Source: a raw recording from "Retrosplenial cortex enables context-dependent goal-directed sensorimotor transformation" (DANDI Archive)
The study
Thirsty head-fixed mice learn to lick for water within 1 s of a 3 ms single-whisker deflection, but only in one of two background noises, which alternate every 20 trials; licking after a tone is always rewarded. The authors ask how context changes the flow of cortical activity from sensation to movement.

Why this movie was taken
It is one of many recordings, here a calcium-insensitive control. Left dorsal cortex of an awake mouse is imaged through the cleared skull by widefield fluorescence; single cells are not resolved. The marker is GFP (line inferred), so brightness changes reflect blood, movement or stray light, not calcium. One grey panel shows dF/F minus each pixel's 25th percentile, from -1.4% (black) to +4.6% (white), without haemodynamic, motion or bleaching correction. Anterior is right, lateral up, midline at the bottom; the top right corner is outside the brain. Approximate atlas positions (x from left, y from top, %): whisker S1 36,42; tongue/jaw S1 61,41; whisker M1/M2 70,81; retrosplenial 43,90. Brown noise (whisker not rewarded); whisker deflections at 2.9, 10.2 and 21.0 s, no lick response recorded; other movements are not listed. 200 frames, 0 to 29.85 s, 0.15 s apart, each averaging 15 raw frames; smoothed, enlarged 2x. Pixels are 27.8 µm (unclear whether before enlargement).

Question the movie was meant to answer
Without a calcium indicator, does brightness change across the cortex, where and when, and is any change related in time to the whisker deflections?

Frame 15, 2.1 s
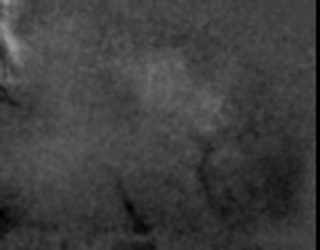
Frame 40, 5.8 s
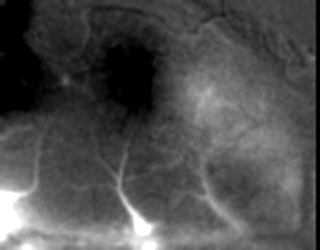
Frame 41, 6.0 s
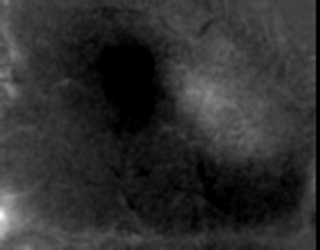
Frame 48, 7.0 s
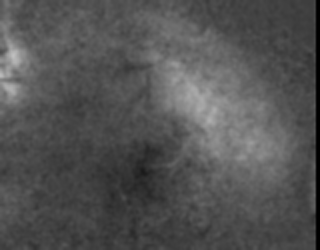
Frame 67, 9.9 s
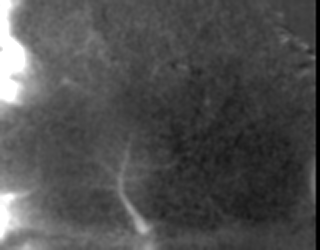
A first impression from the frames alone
Cortex-wide jumps with an indicator-like shape: rise in one or two frames, slower decay, roughly 1.8 s apart within clusters. Seen: nearly all cortex gains about 0.8-1% in one frame near 1.2, 2.85, 4.65, 12.3, 13.65, 15.45, 17.1, 20.4, 22.35 and 26.25 s (weaker near 6.75 s). Within clusters the gaps are about 1.4-2.1 s. The later gaps of 3.3 and 3.9 s are close to twice that, and few or none occur from 6.75 to 12.3 s. After 12.3 s the gain decays over about half a second. The only comparably broad one-frame fall (5.8 to 6.0 s) ends a vein-flash event with shifted edges. Known: vessel tone cannot change within 0.15 s. Inference: fast rise, slower decay and no paired vessel edges resemble synchronous cortical activity reported by a calcium-sensitive or autofluorescent signal, so the inferred GFP identity matters. A postural or respiratory event with slow brain settling is the rival. The flat signal outside the brain is weak evidence against a lamp change, because camera offset could dominate dark pixels.

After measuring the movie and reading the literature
Sudden cortex-wide brightening carries a blood-vessel pattern
In one 30 s clip from a mouse labelled as carrying a dye that does not report nerve activity, the whole imaged cortex brightened abruptly ten times, and in the seven cases that could be tested the brightening was stronger along branching blood vessels, which points to blood rather than nerve-cell calcium, although the cause is untested.

First, what is missing: there is no reflectance channel, raw 100 Hz frames, face video, breathing or heartbeat record. The cause of the jumps is therefore untested, and a blood origin rests on spatial pattern.

The jumps are real. At 10 of 10 listed times the cortical median rises 0.7-1.0% in one 0.15 s frame. The ten maps are alike (mean r 0.83), strongest over whisker S1/S2 and weak at the midline. Steps above 0.6% number ten up and one down. In seven unclipped jumps the peak comes within 0.15-0.45 s; half-decay ranges from 0.15 to 1.2 s in five and is not reached in two, which does not look like one indicator's decay. The 1.8 s rhythm is not established (p=0.053), and only one of three whisker deflections coincides with a jump.

The reader saw no paired vessel edges and leaned towards an activity-like signal. Averaged maps do show vessels: a branching lateral tree gains more than tissue, while medial veins do not share the gain. Slow dark falls carry the same tree with opposite sign (fine-detail r -0.57), and it recurs in this mouse's other session. In 7 of 7 testable jumps, vessel detail relative to the falls is 0.79-1.49, against 0.14 for a synthetic vessel-free brightening. A partly haemodynamic origin is the best reading, about 60% likely.

Several results limit it. A synthetic exact reversal of the falls scores 1.94, above the observed 1.14; the scale is uncalibrated, and the vascular share could be near half. An automatic choice of jumps gives 0.72, and a GCaMP movie gives 0.63, so the test does not separate blood from calcium between mice. Movement is not excluded: jumps do not match the clip's one clear movement pattern, but edge flicker and high-pass content are above the median at all ten, and the left-edge patch brightens with them. The strong asymmetry appears in none of five other movies.

Fifteen-frame averaging hides the true onset, though subtracting a fixed baseline cannot create steps. The clip is 30 s of about 87 min.

The source paper's caption describes trial-averaged GFP controls; no spontaneous jumps were found in the parts read. The nearest paper opened, PMC12119086, reports roughly 1% GFP rises at movement onset and links them to vessel area. What is left as new is the abrupt, asymmetric shape in this one clip. Raw frames aligned to the face video would test both rise time and driver.

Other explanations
CALCIUM INDICATOR / MISLABELLED MOUSE (about 8%). For: fast rise and asymmetry; the genotype is inferred; the vessel test does not separate GFP from GCaMP movies. Against: no whisker-locked focal response at 0 of 3 deflections by eye on the traces; variable decay; vessels brighten more than tissue.
FLAVOPROTEIN AUTOFLUORESCENCE (about 7% as main source, may contribute). For: the vascular share may be only about half. Against: tissue activity should not highlight vessels.
BRAIN MOVEMENT OR FOCUS AS DIRECT OPTICAL CAUSE (about 20%). For: high-pass content is above the median at 10 of 10 jumps (57th-96th percentile, at or above the 95th in 3); the left-edge patch steps up at 10 of 10 (0.2-0.8%); edge flicker at the top right is above the median at 10 of 10 (53rd-94th percentile). Against: 10 of 10 jumps have |r| of at most 0.09 with the 5.7-6.0 s movement pattern, whose own frames give 0.51-0.74 and -0.67; but that template represents one kind of movement and would miss others. Veins and the lateral tree behave differently, unlike simple defocus. Movement is also a possible driver of a blood change.
LAMP, CAMERA OR GAIN STEP (about 5%). Against: non-uniform maps, near zero at the midline, vessel detail. LED power and camera offset could not be checked.

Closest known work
PMC12119086 (opened in four places) is the nearest. Same: activity-independent GFP rises about 1% at locomotion onset; widefield responses are similar; vessel area explains over 80% of GFP variance in example sites; vessel-like patterns sometimes appear; constriction is proposed for the rise; widefield responses are greatly attenuated or absent without a fluorophore, which argues against autofluorescence. Differs: averages around known events, no repeated 0.15-0.45 s single-trial jumps in the passages read. Left as new: only the abrupt, asymmetric time course, in one clip.
PMC8802326 (opened at keyword passages): small twitches and postural changes drive blood-volume signals in awake head-fixed mice; no such fast GFP rise in the passages read.
PMC5759369 (abstract only): green autofluorescence in awake mice needs blood-flow correction.
PMC6893036 (abstract only): respiration modulates cerebral oxygenation in awake mice. The final search, on fast arterial transients, was refused because no searches were left, so absence from print is not established.

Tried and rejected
Periodicity near 1.8 s: p=0.053. Whisker locking: 1 of 3. Movement templates from this movie and the second PB193 session: no correlation at 10 of 10 jumps, but the second-session template did not register movement frames here either (|r| at most 0.08 at 39-41), so it is uninformative. Uniform gain step: against it, non-uniform maps and vessel detail. Vessel ratio as a GFP/GCaMP discriminator: failed, 0.47-1.20 in four GFP movies, 0.63 in one GCaMP movie, 6.06 and unusable in the other because its fall map was not reproducible (split-half r 0.03). The reversal control (1.94) is not calibrated to 1. One script failed and was rerun.
DATA PROCESSING: averaging 15 raw frames can hide the true onset and aliases or blurs heartbeat, so the 0.15 s rise is only an upper bound on an instantaneous step or a blurred faster one. Subtracting each pixel's fixed 25th percentile cannot create a step. Display clipping affects the first three jumps. F0 division with a camera offset could leave vessel detail after a gain change; with an additive offset the dark vessels should gain less, not more, but this was not tested. The excerpt is 30 s of about 87 min, so its rate and asymmetry may not represent the session.

